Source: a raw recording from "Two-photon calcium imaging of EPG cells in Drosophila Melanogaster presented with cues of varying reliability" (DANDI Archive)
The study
The authors image EPG neurons, the head-direction (compass) cells of the Drosophila central complex, in head-fixed flies walking on an air-supported ball. They ask how cue reliability shapes the head-direction signal, and how cues are combined and learned.

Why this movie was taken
It is one of many recordings; this one precedes a block pairing stripe and wind. Adult female fly 33 (60D05/GCaMP7f) has a bright stripe as its only direction cue, in closed loop (it moves with the fly's own turns). GCaMP7f brightens with calcium. The protocerebral bridge, a row of glomeruli in which each half maps all directions, runs across the frame. Top: fluorescence. Bottom: rise above each pixel's 20th percentile in this clip; leftover brain movement also shows there. Two-photon, mean of 12 planes, 3 volumes averaged per frame (about 0.33 s), 0 to 59.49 s, motion-corrected, smoothed, fixed contrast, rotated; may be mirrored. Scale not recorded. The excerpt had the most turning of three random stretches. Cumulative heading (degrees): 0 at 0 s, 115 at 3 s, 60 at 7.5 s, 242 at 15 s, 257 from 25.5 to 31.5 s, 501 at 46.5 s, 91 at 55.5 s, 191 at 58.5 s.

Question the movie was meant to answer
Where along the bridge is EPG activity, and how, if at all, does it change as the fly turns or stops?

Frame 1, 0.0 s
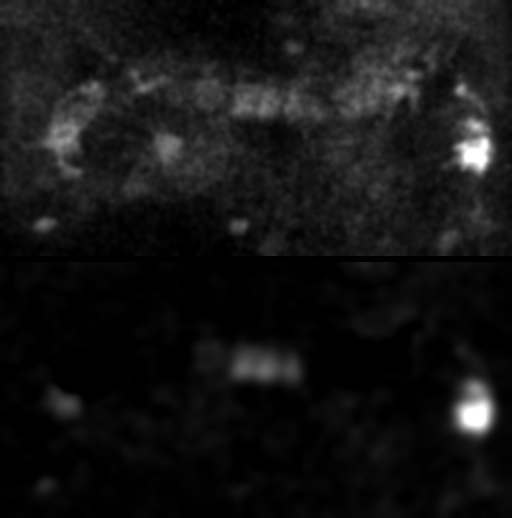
EPG neurons are the fly's compass cells. From other work, each takes input in one sector of the ellipsoid body, a ring-shaped neuropil outside this view, and sends its axon to one bridge glomerulus. Local recurrent excitation and broad inhibition, partly through the bridge's Delta7 neurons, normally hold activity to one "bump" on the ring. Self-motion signals push the bump during turns, and visual ring neurons anchor it to landmarks, here the stripe. Because each bridge half maps all directions, one ring bump should appear as two matching peaks that shift together as the fly turns and hold when she stops. This recording tests that with vision as the only direction cue.

At this moment EPG calcium is concentrated in the outermost glomeruli of one half and in those around the midline, with a weak rise at the opposite outer end; the glomeruli between are near baseline. This fits a single heading rather than three, since the map wraps around: the medial glomeruli of each half encode directions adjacent to those at the lateral ends. The much brighter outer end may reflect unequal expression or imaging depth as well as activity. The steady spot beneath the bridge shows no rise, so it is probably baseline fluorescence. One frame cannot show how the peaks follow turning.

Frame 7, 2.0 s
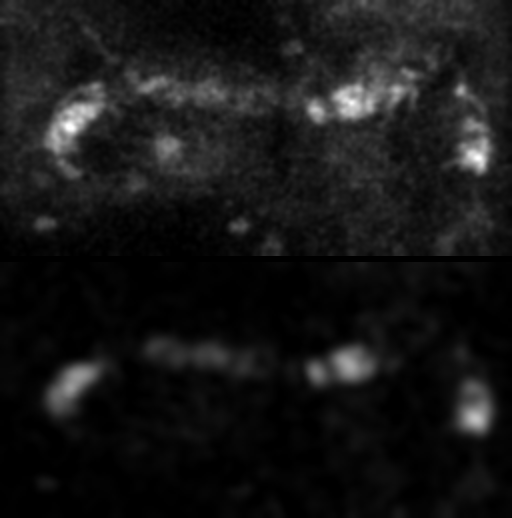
The EPG population moves its heading signal to a new direction. In the first 0.7 s the bump edges along the bridge as heading starts to rise (33 degrees by 1.5 s): the faint limb end falls silent and activity beside the midline spreads into that half, while the bright outer end holds. At about 1.6 s calcium starts rising together at the limb and in inner glomeruli of the half holding the bright end. By 2.0 s these sites form a strong, fairly matched pair, while the old outer peak has dimmed but not vanished.

One ring bump can reach this pair by two routes of roughly half a turn each. Sweeping on in the opening direction, through the limb's half, fits the further rise to 115 degrees at 3 s and the weak activity spread along that half's inner glomeruli. Crossing the map's edge the other way would run against the turn, yet the limb's outermost part and the glomeruli just across the midline do light first, so the path is uncertain. Either way the bump moves further than the fly turns. Self-motion input and the moving stripe are the probable drive; the lingering old peak probably reflects residual calcium, slow GCaMP7f decay and frame averaging rather than two headings.

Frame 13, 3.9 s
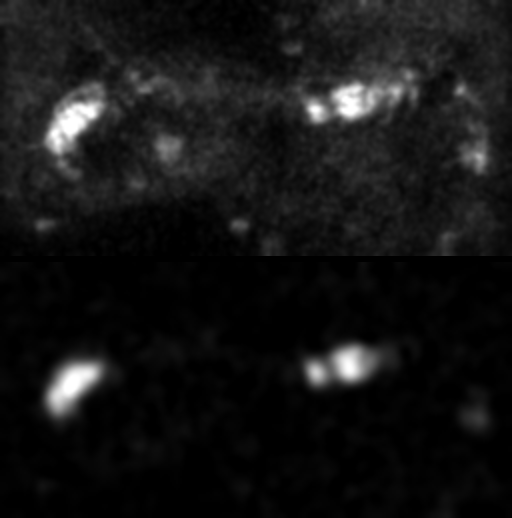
The EPG network settles onto the new heading, going from a mixed pattern to one clean pair of peaks. Between 2.0 and 3.9 s calcium doubles in the limb that lit up at 1.6 s and rises by about half in the opposite half's inner glomeruli, while both sites stay almost in place. The old outer peak fades to a faint remnant, mostly by 3.3 s, which supports reading it as residual calcium plus GCaMP7f decay rather than a second heading. Recurrent excitation and broad inhibition probably sharpen the winning bump while its competitors fall silent.

The weak activity beside the strengthening limb is gone by 3.6 s, its patch nearest that limb fading last. This could be the trail of a bump sweeping outward through that half, the route that matches the rise in heading; the other half shows no clear matching trail, so the route stays open. Heading climbs 82 degrees between 1.5 and 3 s, but the bump has moved roughly half a turn, so its offset from heading has shifted.

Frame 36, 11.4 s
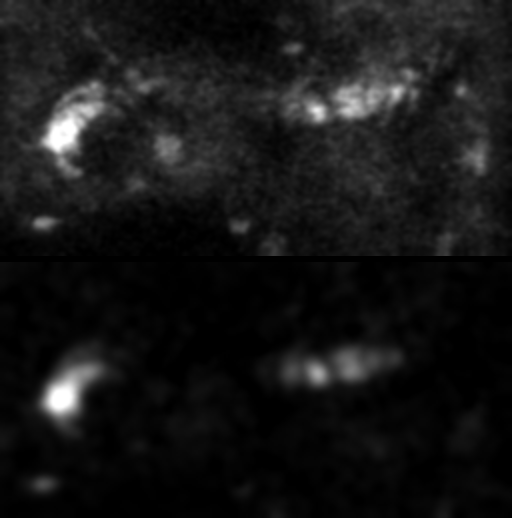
The compass first holds its direction although the fly turns back, then moves on. From 3.9 to 8.8 s the EPG peaks stay in place apart from a drift of roughly 10 degrees on the map: away from the outer end in one limb, and slightly away from the midline in the other half. Heading had fallen from 115 to 67 degrees between 3 and 4.5 s and then stayed near 60, so the bump all but ignored a 50 degree return turn. Both copies also dim by a third or more while she turns little, perhaps because movement drive is weaker.

From about 9.2 s both copies brighten, and by 11.4 s the limb's peak lies nearer the outer end, while dimmer activity in the other half has spread toward the midline. Both copies thus reverse together along the bridge, as one ring bump should, as heading climbs from 75 degrees at 9 s to 149 at 10.5 s; the bump covers roughly half that angle. A rise in heading therefore drives this direction, which supports a sweep through the limb's half in the earlier turn, if that shift also followed the turn.

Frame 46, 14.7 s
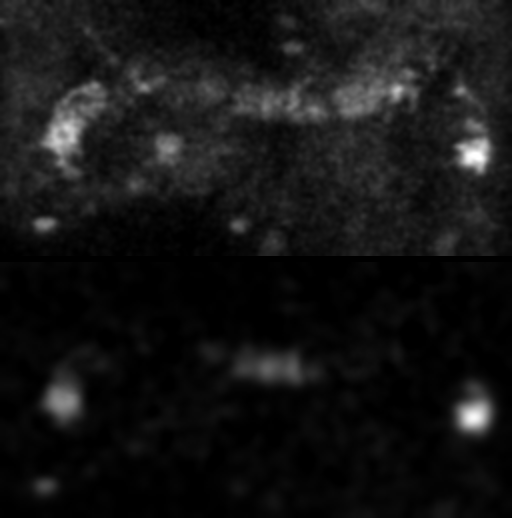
The EPG bump crosses the seam of the bridge map. Until 13.7 s the compass almost holds, with a small drift back away from the seam as calcium builds in the half's inner glomeruli opposite the limb. Over the next second both copies advance: activity beside the midline spreads across it, that half's outer end lights up, and the limb contracts to its outermost part. By 14.7 s the inner peak is gone. Both copies moving the same way, then reappearing at the other end of their half, is what one bump on a ring predicts; self-motion input and the moving stripe probably drive it.

The pattern now resembles that at 0 s, although heading is near 242 degrees rather than a full turn. Bump-to-heading offset has therefore probably shifted, perhaps through imperfect gain or weak stripe anchoring. The inner peak's loss within about 0.6 s also makes slow GCaMP7f decay a weaker explanation for the remnant that lingered past 2 s.

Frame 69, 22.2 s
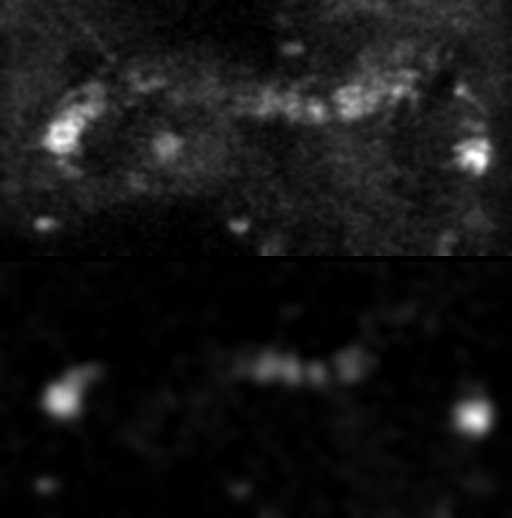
The EPG compass stays near the map's seam but rocks back and forth across it as the fly makes small turns. By 16.0 s the bump has gone a little further in the rising-heading direction: activity beside the midline reaches deeper into the limb's half, the limb keeps only a dim outermost patch, and the opposite outer end gains a second active patch just inward. By 18.3 s it has reversed, with calcium climbing back up the limb and reappearing in the opposite half's inner glomeruli. It returns by 19.6 to 20.9 s, then swings back by 22.2 s.

Activity at both outer ends and the midline shifts in step, as one wrapped bump should, while the spot beneath the bridge stays put, so leftover brain motion is an unlikely cause. The swings follow the heading record: it falls from 242 degrees at 15 s to 219 at 18 s, climbs to 275 at 21 s and drops to 224 at 22.5 s. Left-right turns therefore probably drive the rocking, rather than drift in a weakly anchored network. The first swing comes late and suddenly: the bump holds through the slow fall, then shifts at 18.3 s.

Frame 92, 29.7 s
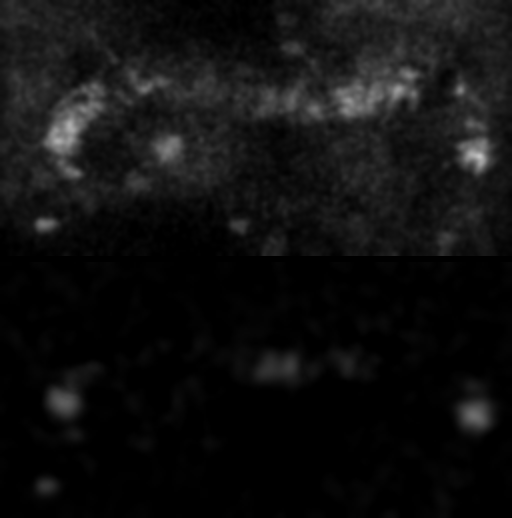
The EPG compass makes a last swing, then holds its direction while its calcium signal fades. The backward swing peaks at 22.6 to 22.9 s, when the limb and the opposite half's inner glomeruli are strongest, matching the heading of 224 degrees at 22.5 s. By 23.5 s the bump returns in the rising-heading direction: the limb's peak contracts to its outer part and those inner glomeruli fall quiet. Heading reaches 259 degrees at 24 s. From then to 29.7 s the peaks at both outer ends and beside the midline stay in place, apart from one brief, weaker excursion back near 25.2 s. From about 26.5 s all three dim, by roughly half and most at the opposite outer end, while the spot beneath the bridge stays steady, making bleaching or a focus shift less likely.

Heading is 257 degrees from 25.5 to 31.5 s, so she has probably stopped turning; forward walking is not reported. Recurrent excitation and the stationary stripe could both hold the bump, and weaker movement-related drive probably lowers its amplitude: EPG bump intensity rises with turning speed in other flies (PMC5440168), and other recordings of this dataset fade when heading stays constant. This stability makes spontaneous drift a less likely cause of the earlier rocking. Faint inner activity at 29.7 s is too weak to call a shift.

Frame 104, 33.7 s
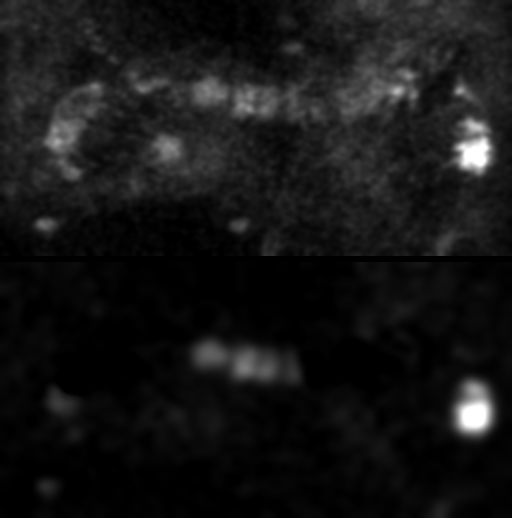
The EPG compass ends its quiet hold: activity first strengthens in place, then the bump shifts quickly along the bridge. Through 32.4 s the peaks at both outer ends and beside the midline stay faint and nearly stationary, matching the flat heading to 31.5 s. By 33.0 s calcium rises mainly in the limb and around the midline with little displacement, and heading is only 17 degrees higher, at 274. By 33.7 s the limb has nearly emptied, midline activity has moved deeper into its half, and the opposite outer end has brightened sharply and extended just inward. At 33.3 s the pattern is already intermediate, so this is a fast shift over less than a second rather than a clear jump.

All these changes run the same way along the bridge, as one wrapped bump should, and in the rising-heading direction seen before 14.7 s. Heading climbs from 274 degrees at 33.0 s to 349 at 34.5 s, and the bump's shift is of similar size. Renewed movement probably raised EPG drive before turn signals and the moving stripe shifted the bump. Recovery within about a second also argues against bleaching as the cause of the dimming.

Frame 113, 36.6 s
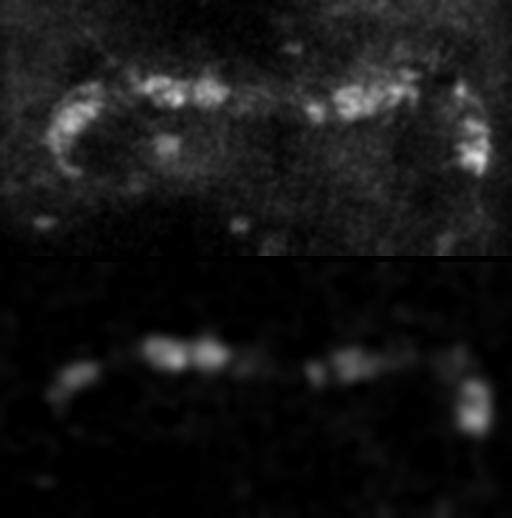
The EPG compass first holds its new direction, then shifts abruptly. From 33.7 to 36.0 s calcium stays at the bright outer end and beside the midline; the limb goes quiet and the midline peak dims slightly in place. The fly nevertheless keeps turning, from 349 degrees at 34.5 s to 389 at 36 s, so the bump lags her by about 40 degrees here.

By 36.6 s activity in the limb's half has moved from the midline toward the limb, and the limb itself has lit. In the other half the outer end has dimmed, with weak activity just inward of it and a stronger rise in the inner glomeruli. These changes fit both bump copies moving in the rising-heading direction, toward the limb-plus-inner-glomeruli pair seen at 3.9 s. Heading goes on climbing after 36 s, so turn signals and the moving stripe are the likely drive, partly catching up with the turn already made.

Several sites active at once resembles the mixed pattern at 2.0 s: averaging volumes during a fast sweep, plus GCaMP7f decay, probably blends old and new positions. A jump between positions remains possible.

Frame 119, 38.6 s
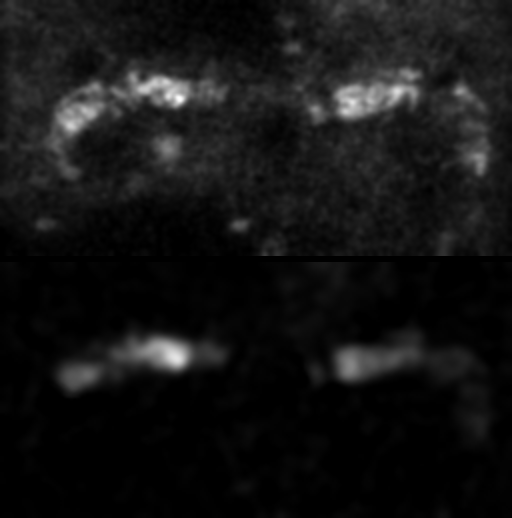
The EPG bump completes its shift onto the limb-and-inner-glomeruli pair, then turns back. From 36.6 to 37.9 s calcium builds in the limb and the opposite half's inner glomeruli while that half's bright outer end and the patch nearest the midline fade. In the limb's half two separate peaks coexist for over a second, the limb and a patch further toward the midline, with the well-labelled glomeruli between them staying dim. The other half has a similar trough outward of its inner peak. Since the patch does not fade steadily, slow GCaMP7f decay alone does not explain it; a jump, or fast to-and-fro movement averaged within frames, now seems likelier than a slow slide. Heading rises from 389 degrees at 36 s to 442 at 37.5 s.

By 38.2 s, and clearly at 38.6 s, the limb dims as the neighbouring glomeruli toward the midline brighten; in the other half, activity leaves the innermost glomerulus and spreads outward. Both copies thus move in the falling-heading direction. Heading has stopped climbing, at 439 degrees by 39 s, so a small counter-turn is possible, or a stripe-driven correction of an overshoot; samples 1.5 s apart cannot decide.

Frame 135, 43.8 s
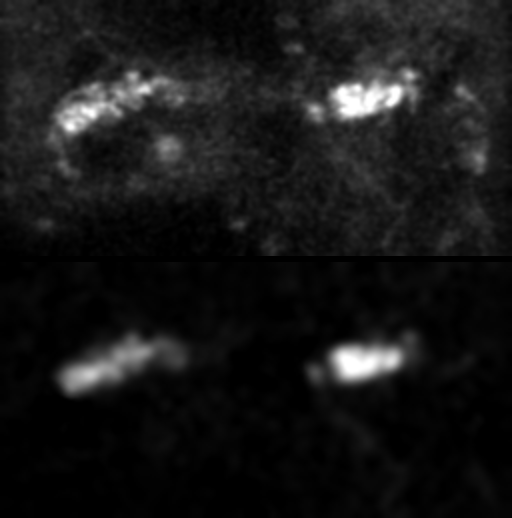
The EPG compass holds its new direction for about four seconds although the fly turns back, then advances again. From 38.6 to 42.8 s one peak stays on the glomeruli just inward of the limb and its partner on the opposite half's inner glomeruli. The limb fades overall, with a brief partial recovery near 40 s, and weak flanking activity nearer the midline and toward the opposite outer end waxes and wanes, strongest near 41 to 42 s. Heading falls from 439 degrees at 39 s to 391 at 40.5 s and 387 at 42 s, yet the bump makes no matching shift, so about 50 degrees of turning go largely untracked; the bump may already have made part of this move at 38.6 s. The peaks stay much brighter than in the quiet hold before 31.5 s, as expected of a moving fly.

By 43.8 s calcium has moved back into the limb, while the opposite peak has brightened sharply, lost its outward spread and lit the innermost glomerulus. Both copies thus move in the rising-heading direction as heading climbs again, to 416 degrees at 43.5 s; turn signals and the moving stripe probably drive it. The stronger gain in one half might reflect turn-related asymmetric input, or simply unequal sampling of the halves.

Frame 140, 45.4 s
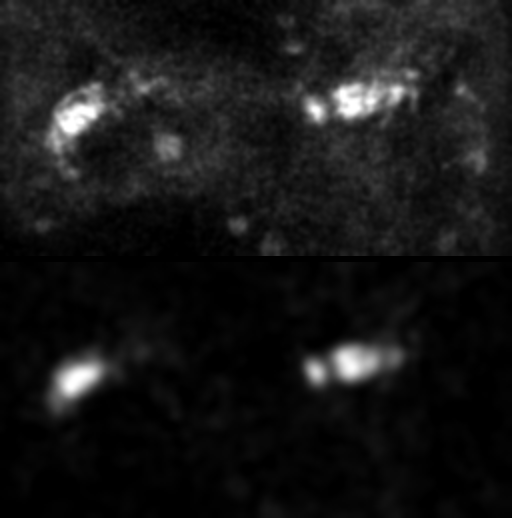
The EPG bump keeps advancing in the rising-heading direction, now as a gradual slide. Between 43.8 and 45.4 s calcium concentrates in the limb as the glomeruli trailing toward the midline fade, and by 45.4 s activity reaches slightly farther outward. In the opposite half the innermost glomerulus strengthens steadily while the outward side of the peak dims. Both copies thus shift together by less than their own width, unlike the abrupt change at 36.6 s. Heading climbs from 416 degrees at 43.5 s to 464 at 45 s, so turn signals and the moving stripe probably drive the shift, with broad inhibition and GCaMP7f decay clearing the trailing side.

The two peaks are now similarly bright, so a fixed sampling difference between halves cannot alone explain the imbalance at 43.8 s.

Since 464 degrees is equivalent to 104, this limb-and-inner pair is not tied to one exact heading: it was also active near 166 degrees at 13.4 s and was held at 60 to 67 degrees from 4.5 to 7.5 s. The bump-to-heading offset now lies nearer the value at 13.4 s than the early one, so the stripe may be holding it only loosely.

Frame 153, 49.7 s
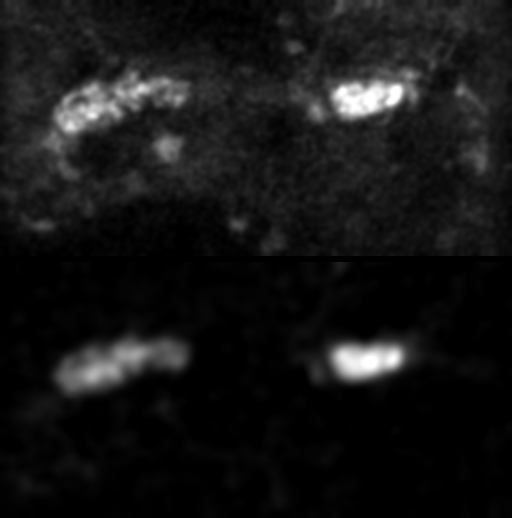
The EPG compass reaches its furthest point in the rising-heading direction, then turns back later than the fly. At about 45.8 to 46.7 s calcium extends furthest outward in the limb while the opposite half's innermost glomerulus stays active, matching the 501 degrees recorded at 46.5 s. Heading then falls to 446 degrees by 48 s, yet through 49.0 s both copies only creep back: the limb loses its outer edge and gains a weak shoulder toward the midline, and the opposite peak strengthens just outward of the innermost glomerulus.

By 49.7 s the reversal is abrupt. Limb activity dims and stretches well toward the midline, while the opposite innermost glomerulus nearly empties and its neighbours outward brighten. Heading is already 414 degrees at 49.5 s, so the bump follows the turn with a delay of a second or more, and only in part. Turn signals and the moving stripe are the probable drivers. Averaging a fast sweep plus GCaMP7f decay may blur the limb's copy, but does not explain why its partner stays compact.

That partner is the brighter copy, as at 43.8 s when the bump moved the other way, which weakens my suggestion of turn-direction-dependent input.

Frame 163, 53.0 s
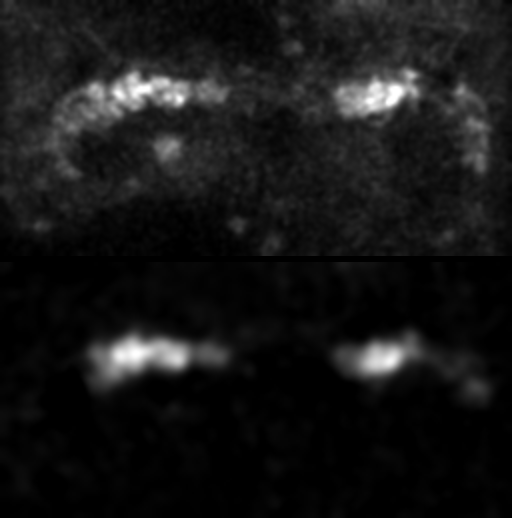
The EPG compass continues in the falling-heading direction, but in steps that do not match the turn. From 49.7 to 51.3 s the limb's copy loses its outer part and concentrates toward the midline, while the opposite copy dims at its inner edge; heading is nearly flat then, 414 degrees at 49.5 s and 423 at 51 s, so this is probably the bump catching up. By 52.0 to 52.3 s both shift slightly back, and the opposite copy brightens again, although heading is falling, to 372 degrees at 52.5 s. Because both copies reverse together, the bump itself probably wobbled; a delayed response to the small rise at 51 s is possible.

By 53.0 s both advance again: calcium in the limb's half reaches a new patch nearer the midline, and the opposite peak moves outward with weak activity appearing at that half's outer end. That distant patch is probably the bump's leading edge, blurred by averaging during a fast sweep.

By 52.5 s heading has dropped 129 degrees from its 46.5 s peak, while the bump has gone back only about half as far. The network is thus under-tracking the turn.

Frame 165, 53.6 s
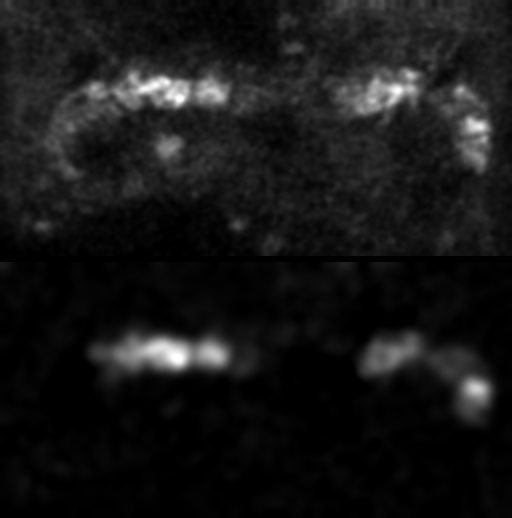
The EPG bump keeps moving in the falling-heading direction, with both copies shifting together over about 0.6 s. In the limb's half, calcium slides toward the midline as one continuous band: the limb side fades while the patch nearer the midline brightens. In the opposite half, the inner glomeruli dim, losing their midline side first, as the outer end brightens steadily to become that half's strongest site. This supports reading the weak outer patch at 53.0 s as the bump's leading edge. Turn signals and the moving stripe probably drive the shift, fitting the fast fall in heading that follows 372 degrees at 52.5 s.

The glomeruli between the two sites rise only weakly, although the partner copy is continuous, so they are probably poorly sampled or weakly labelled; they are among the dimmest of the bridge throughout. The bump is moving quickly now, but still trails the turn.

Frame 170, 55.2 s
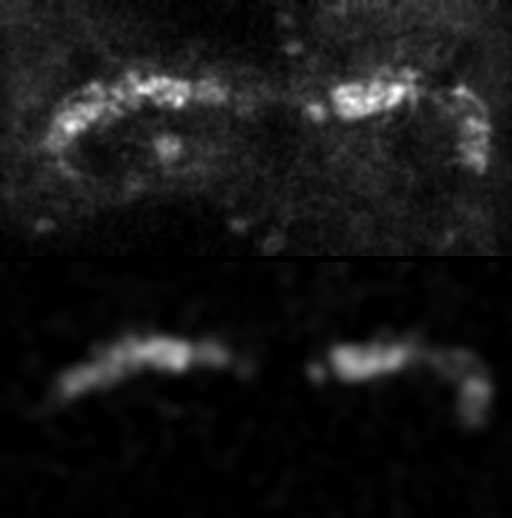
The EPG network abruptly moves its heading signal from the middle-and-outer-end pair back toward the limb-and-inner-glomeruli pair. Through 54.3 s both copies still edge in the falling-heading direction: a weak patch rises nearer the midline in the limb's half, and the opposite outer end stays strong as its inner glomeruli dim. Heading is already down to 253 degrees at 54 s, 248 below its peak, but the bump has covered only about half that angle. From 54.6 s those inner glomeruli rebrighten, first gaining their midline side, and by 55.2 s the innermost glomerulus and the limb are lit while the outer end and midline-side patch fade.

Two paths could produce this. A fast sweep onward across the seam would re-enter at the limb and midline and suits the continuing fall in heading; a faint, brief flicker in the outermost limb and just across the midline at 54.9 s is consistent with it, but similar flickers accompany other abrupt shifts. A backward slide against the turn is shorter, and strong midline activity never appears; the stripe could then be pulling a lagging bump to its proper place by the shorter way. Averaging and GCaMP7f decay leave old and new positions mixed, so the path is unresolved.

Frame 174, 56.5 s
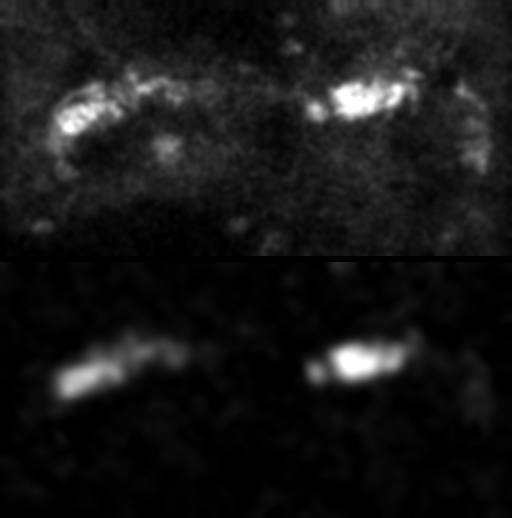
The EPG bump first settles, then turns back in the rising-heading direction. From 55.2 to 55.9 s the old activity at the outer end of one half and nearer the midline in the limb's half fades, while the inner glomeruli strengthen and the innermost one dims. From 56.2 s the limb's half loses its midline-side activity, and by 56.5 s calcium concentrates in the limb as its partner brightens sharply and relights the innermost glomerulus. Both copies thus shift together as heading starts up again from 91 degrees at 55.5 s; turn signals and the moving stripe probably drive it, with inhibition and GCaMP7f decay clearing the trailing side.

The innermost glomerulus lighting, then yielding to its outward neighbours, modestly favours the onward sweep over the backward slide. Near 55.5 s the bump also sits to the falling-heading side of its 46.5 s position, as 91 versus 141 degrees predicts. The offset was therefore roughly regained, probably through the stripe, after the bump had trailed the large turn by about 100 degrees at 54 s.

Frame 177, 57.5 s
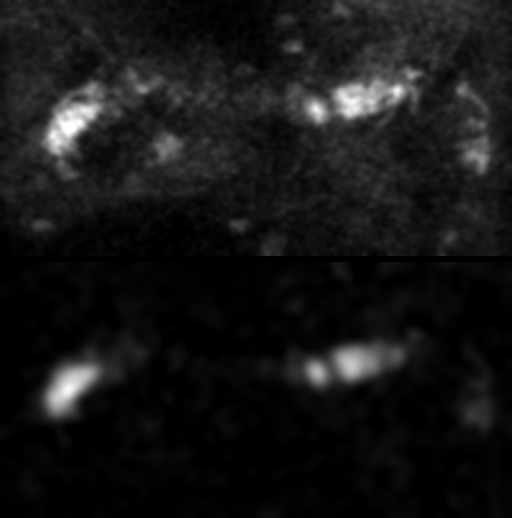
The EPG bump keeps sliding in the rising-heading direction, gradually over about a second. In the limb's half, the dim trail toward the midline fades first, mostly by 56.9 s. The limb peak then brightens and extends outward through 57.2 and 57.5 s as its inner flank empties. In the opposite half the main inner peak stays strong until 57.2 s, then dims as the innermost glomerulus brightens, with faint activity appearing on its midline side.

Both copies thus advance together, fitting the climb from 91 degrees at 55.5 s to 191 at 58.5 s. Turn signals and the moving stripe probably drive this, with inhibition and GCaMP7f decay clearing the trailing side. A weak rise at that half's outer end may be the bump's edge starting to wrap across the seam, though it is barely above the earlier faint signal.

The limb is now the brighter copy, although the direction matches 43.8 s, when its partner was brighter; this further weakens turn direction as the cause of the imbalance.

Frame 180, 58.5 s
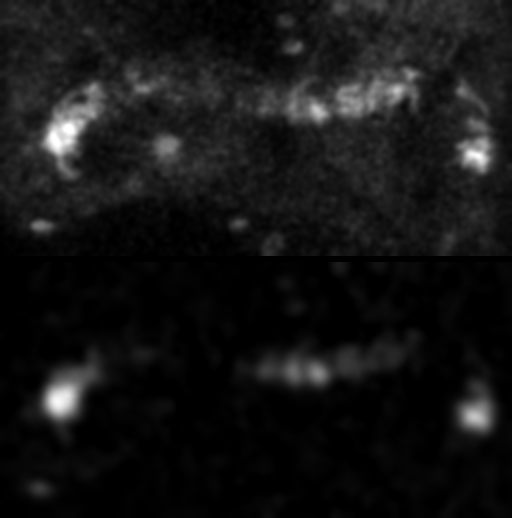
The EPG bump crosses the seam of the bridge map, still in the rising-heading direction. Over about a second, calcium drains from the inner glomeruli that held the peak at 57.5 s. The innermost glomerulus stays active, though dimmer, and activity spreads from it across the midline. That half's outer end brightens in every frame while the limb contracts to its outer part. This confirms the weak outer-end rise at 57.5 s as the bump's leading edge.

The steady exchange looks like a gradual slide, with turn signals and the moving stripe as the probable drive and inhibition plus GCaMP7f decay clearing the trailing side.

Heading reaches 191 degrees. The bump sits past its position at 141 degrees (46.5 s) and not quite as far as at about 242 degrees (14.7 s), where the limb was confined to its outermost part. It closely resembles the pattern at 18.6 s, shortly after 219 degrees. That order suggests a preferred offset, probably set by the stripe, to which the bump returns after lagging or overshooting. The opening seam pattern at 0 degrees lies off it, as do the positions held around 4.5 to 7.5 s and reached near 54 s.

